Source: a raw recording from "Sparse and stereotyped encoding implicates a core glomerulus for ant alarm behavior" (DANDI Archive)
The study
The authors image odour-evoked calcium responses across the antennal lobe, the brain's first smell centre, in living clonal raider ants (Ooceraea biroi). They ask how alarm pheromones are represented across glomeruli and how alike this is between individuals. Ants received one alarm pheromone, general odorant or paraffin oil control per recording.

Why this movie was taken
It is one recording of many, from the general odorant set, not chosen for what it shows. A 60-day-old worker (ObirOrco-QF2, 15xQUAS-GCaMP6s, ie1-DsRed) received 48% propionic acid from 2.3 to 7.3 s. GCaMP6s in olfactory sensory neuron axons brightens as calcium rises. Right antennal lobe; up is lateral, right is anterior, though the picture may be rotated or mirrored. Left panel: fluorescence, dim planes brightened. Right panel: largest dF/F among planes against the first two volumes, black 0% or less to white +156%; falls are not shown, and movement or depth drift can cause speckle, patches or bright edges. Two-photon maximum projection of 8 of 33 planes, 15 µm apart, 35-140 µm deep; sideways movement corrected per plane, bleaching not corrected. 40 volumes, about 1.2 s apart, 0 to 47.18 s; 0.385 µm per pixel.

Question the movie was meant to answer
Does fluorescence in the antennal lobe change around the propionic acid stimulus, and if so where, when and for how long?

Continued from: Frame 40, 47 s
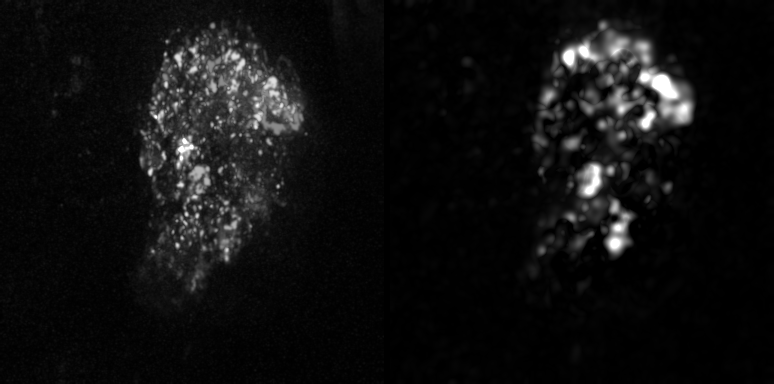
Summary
Olfactory sensory axons enter the antennal lobe and, in insects generally, converge by receptor type on glomeruli, where odour-driven spikes admit calcium and brighten GCaMP6s. At 0 s, baseline signal already outlined ring-like and folded glomeruli, and the two baseline volumes sampled different depths. During propionic acid (2.3 to 7.3 s), dF/F stayed weak; a middle patch of 20 to 30% was no stronger than before the odour. A glomerulus at the inner border of the large curved one then rose from about 10 s to 98% at 16 s while the rest of the lobe was nearly still. The middle glomerulus rose from about 16 to 19 s, to 70 to 80%. Both stayed high to 28 s. The curved glomerulus dimmed by about 30% by 13 s (rest of the lobe about 10%) and recovered by about 29 s. From 29 s the brain moved repeatedly between a few positions, redrawing glomeruli and producing lateral rims of dF/F at 39 and 47 s. Whenever it returned near the plateau position (38, 42 to 46 s), both glomeruli were dimmer, the first about 17% by 46 s.

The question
Yes, but late and in few glomeruli. I saw no broad or strong rise during the odour. The glomerulus beside the curved one brightened about 3 s after nominal offset (10 to 13 s), peaked at 16 s, stayed high to 28 s and was much weaker by 42 to 46 s. The middle glomerulus followed from 16 to 19 s with less certainty, because its signal depends more on depth. A delayed propionic acid response is probable for the first: its onset came with almost unchanged anatomy, and two other ants given this odour show a similar slow rise in a similar place. A second propionic acid recording from this ant did not show it clearly, but that brain moved throughout. The 30, 31, 39 and 47 s surges are mainly movement. Without a paraffin oil comparison, odour specificity is unproven, and sampling 8 of 33 planes could miss other glomeruli.

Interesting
1. The glomerulus beside the curved one brightened after the odour and decayed over tens of seconds. Slow odour build-up, lingering acid, an off-response or prolonged firing could explain it; fly sensory axons show off and prolonged responses (PMC5960692). Confidence is moderate for calcium, lower for odour specificity. Repeated propionic acid and paraffin oil trials, with odour concentration measured at the antenna, would test it.

2. The large curved glomerulus dimmed while its neighbour brightened, then recovered. Similar dimming appears in the second propionic acid recording from this ant and, more weakly, in another ant. Odours can inhibit resting firing in fly sensory neurons (PMC5676773), but tilt could contribute. Confidence is low to moderate. Three-dimensional registration and maps that show falls would separate these.

3. Lateral dF/F recurs at about 30 to 31, 39 and 47 s as similar anatomy returns, suggesting gut, haemolymph or muscle-driven brain movement. Confidence is high that movement recurs, low that it is periodic. Filming the body alongside a calcium-insensitive label in the same axons would test this.

4. Many glomeruli have bright, beaded rims and dark cores, as if sensory terminals occupy a shell around other neurons' processes; hornet sensory axons likewise penetrate the glomerular outer rim (PMC5469875). Confidence is fairly high. Anti-GFP staining with synaptic and projection neuron labels would test it.

